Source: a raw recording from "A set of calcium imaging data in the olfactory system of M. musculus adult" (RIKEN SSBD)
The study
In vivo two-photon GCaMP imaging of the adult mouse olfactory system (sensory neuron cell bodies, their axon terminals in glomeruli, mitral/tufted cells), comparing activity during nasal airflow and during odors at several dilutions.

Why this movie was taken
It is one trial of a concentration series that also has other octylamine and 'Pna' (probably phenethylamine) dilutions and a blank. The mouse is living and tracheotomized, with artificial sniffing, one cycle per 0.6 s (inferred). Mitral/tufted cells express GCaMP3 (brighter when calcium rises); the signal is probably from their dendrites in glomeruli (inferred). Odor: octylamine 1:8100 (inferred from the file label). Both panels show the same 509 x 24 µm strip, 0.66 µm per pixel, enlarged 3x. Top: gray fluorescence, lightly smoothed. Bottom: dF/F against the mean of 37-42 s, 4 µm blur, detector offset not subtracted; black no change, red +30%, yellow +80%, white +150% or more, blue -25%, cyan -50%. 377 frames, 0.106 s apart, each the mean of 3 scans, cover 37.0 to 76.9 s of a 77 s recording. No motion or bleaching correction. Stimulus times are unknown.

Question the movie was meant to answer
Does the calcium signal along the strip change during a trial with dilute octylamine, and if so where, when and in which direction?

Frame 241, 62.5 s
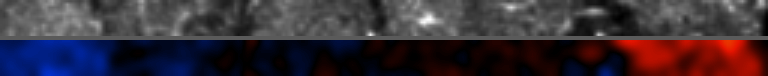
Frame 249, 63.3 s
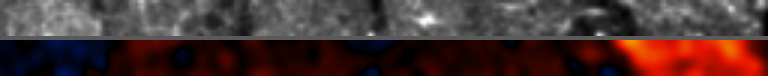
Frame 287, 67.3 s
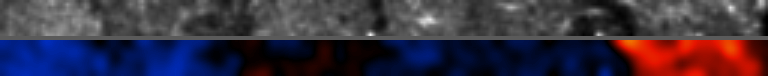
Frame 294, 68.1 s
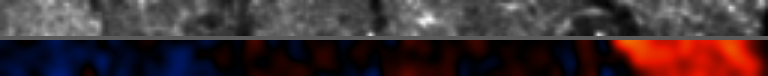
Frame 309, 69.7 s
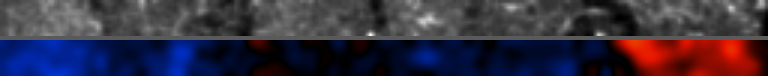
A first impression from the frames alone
After the odor response falls, the far tufts ripple in opposition to the sniff cycle of the other tufts. Seen and measured in the notes: before odor the far tufts swing with the others; during odor they lead the intervening tufts by about 0.1-0.15 s; after about 62.5 s they crest when the others are lowest, as at 63.1 and 67.9 s. One glomerulus therefore takes three timing relations in one trial. A uniform brightness change cannot do this. Inference: clean inhaled air may transiently dilute retained octylamine, or airflow-driven neighbours may inhibit these tufts. The dilution model also predicts the rise when flow stops. Motion at the sniff rate could change sign if the bright structures change.

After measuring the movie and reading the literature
After an odor, one glomerulus pulses upside down
In one of two octylamine trials from a single living mouse, a patch of smell-processing nerve branches that normally brightened with each puff of air through the nose dimmed with each puff for about seven seconds after its main odor response had fallen; the cause is untested.

First, what is missing. The inverted ripple is in 1 of 2 octylamine trials and 0 of 3 other trials, in one glomerular domain of one mouse. There is no same-dose repeat, nasal pressure trace, red motion label or inhibition block, so cause is untested, and odor and airflow times are inferred.

In that trial the observation is sound. Mitral/tufted tufts brighten and dim with each 0.6 s artificial sniff. The far domain R is 3 ms from the reference before octylamine, 123 ms ahead during it, and 180 degrees away from 62.9 to 69.8 s (coherence 0.94, 10 cycles), while the other glomerular domains keep their phase. The post ripple is three times the 95% noise limit, holds from 66.4 s, and survives without filtering.

Averaging did not make it: even frames, odd frames and the separate dF/F panel agree, and all domains share the sampling. Nor does it look like movement. Every R pixel inverts, dim and bright parts by the same 4-5%, and image gradients explain nothing. Axial motion is not measured directly, but octylamine 1:900 shows similar bright tufts without the ripple.

That trial is also the main evidence against a general rule: R keeps a plateau, yet its ripple is at noise level (p 0.60). In the blank and Pna trials R stays in phase. What repeats in 2 of 2 octylamine trials is a rise when airflow apparently stops, 57% and 55% of the pre-odor level, well beyond changes during flow. In the other three trials R falls, though the two Pna falls are no larger than ordinary changes. A simple delayed excitation would predict a fall.

Two causes remain close. Retained octylamine thinned by each puff of clean air (about 45%) would explain the plateau, the selectivity and the rise, but not the missing ripple at 1:900. Inhibition by airflow-driven neighbours (about 35%) fits the missing ripple, because the intervening tufts are suppressed there. Yet L and B keep rippling, R stays at noise level when the intervening tufts recover, and cycle amplitudes show no clear coupling.

The nearest opened work found respiration-locked potentials in rat mitral/tufted cells turning from upward to downward during odor in 4 of 6 cells. Left as new is a post-odor inversion across one whole glomerulus with a rise at airflow stop. The probable source, Iwata et al. 2017, could not be read and may show it. I score it as a new, unreplicated case of a known kind.

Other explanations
1. Inhibition by airflow-driven neighbours, about 35%. For: minimum correlation at zero lag; in 1:900 D and E are suppressed and the R ripple is absent; R's change at stop follows L's within about 0.2 s in the main trial. Against: L and B still ripple in 1:900; when D and E recover (67-70 s) the R ripple is still incoherent (0.49, n=5) and at noise level from 66.4 s (p 0.49); cycle amplitudes of R and neighbours show no clear relation (r -0.38 to +0.25, n=11). A mixture with dilution is possible.

2. Excitation in the no-flow or outflow phase by residual odor, about 12%. It overlaps the dilution reading; nasal pressure is needed.

3. Motion, focus or display, under 5%. Same-sign fractional change, no gradient term, other domains unchanged, and octylamine 1:900 shows similarly structured bright tufts without the ripple. Axial motion and a red label are not measurable here. A sniff-locked lateral shift of about 0.1 px was measured and is too small and of the wrong pattern.

4. Chance ripple in this trial, under 1%. That says nothing about whether it would recur in a repeat.

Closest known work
Nearest opened: PMC3432043 (passages), intracellular recording of rat mitral/tufted cells. Respiration-locked potentials go from upward to downward during odor in 4 of 6 upward cells; downward ones are attributed to lateral inhibition. Same: breathing-locked polarity reverses with odor. Differs: single cells, during odor. Left as new: the inversion after the main odor response, across a whole glomerulus, with a rise at airflow stop.

PMC13066794 (passages): persistent post-odor patterns in mouse bulb dendrites, anticorrelated with the odor response. Differs: across glomeruli and over seconds; no sniff phase in the passages read.

PMC8059884 (passages): glutamate input to mitral/tufted dendrites; tonic responses, lost breathing coupling, slow post-odor return, suppression mirrored in the input. Favours a peripheral reading; no antiphase ripple in passages read.

PMC5179112 (passages): respiration-driven inhibition shifts mitral/tufted phase; optogenetic input and model.

PMC7378796 (passages): sniff-locked GCaMP signals and their lag; no reversal in passages read.

PMC10957668 (passages): mitral and tufted cells fire at different breathing phases.

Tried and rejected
Tested and rejected: lateral motion, saturation, uniform brightness and random ripple.

Averaging, filtering, excerpting: frames are means of 3 scans at 5.7 frames per cycle. Even and odd frames give the same inversion (156 and 172 deg), as does the separate dF/F panel (163 deg) and a fit with no high-pass filter. All domains share the sampling and only R inverts. dF/F baseline choice does not enter the gray panel. The excerpt starts at 37 s, so earlier history is unknown.

Went against the reading: no ripple in octylamine 1:900 nor when D and E recover there; no clear cycle-amplitude coupling with neighbours; no reversal in the Pna-responsive domain C; Pna falls of R at stop do not exceed within-flow changes. Octylamine 1:2700 was unavailable.

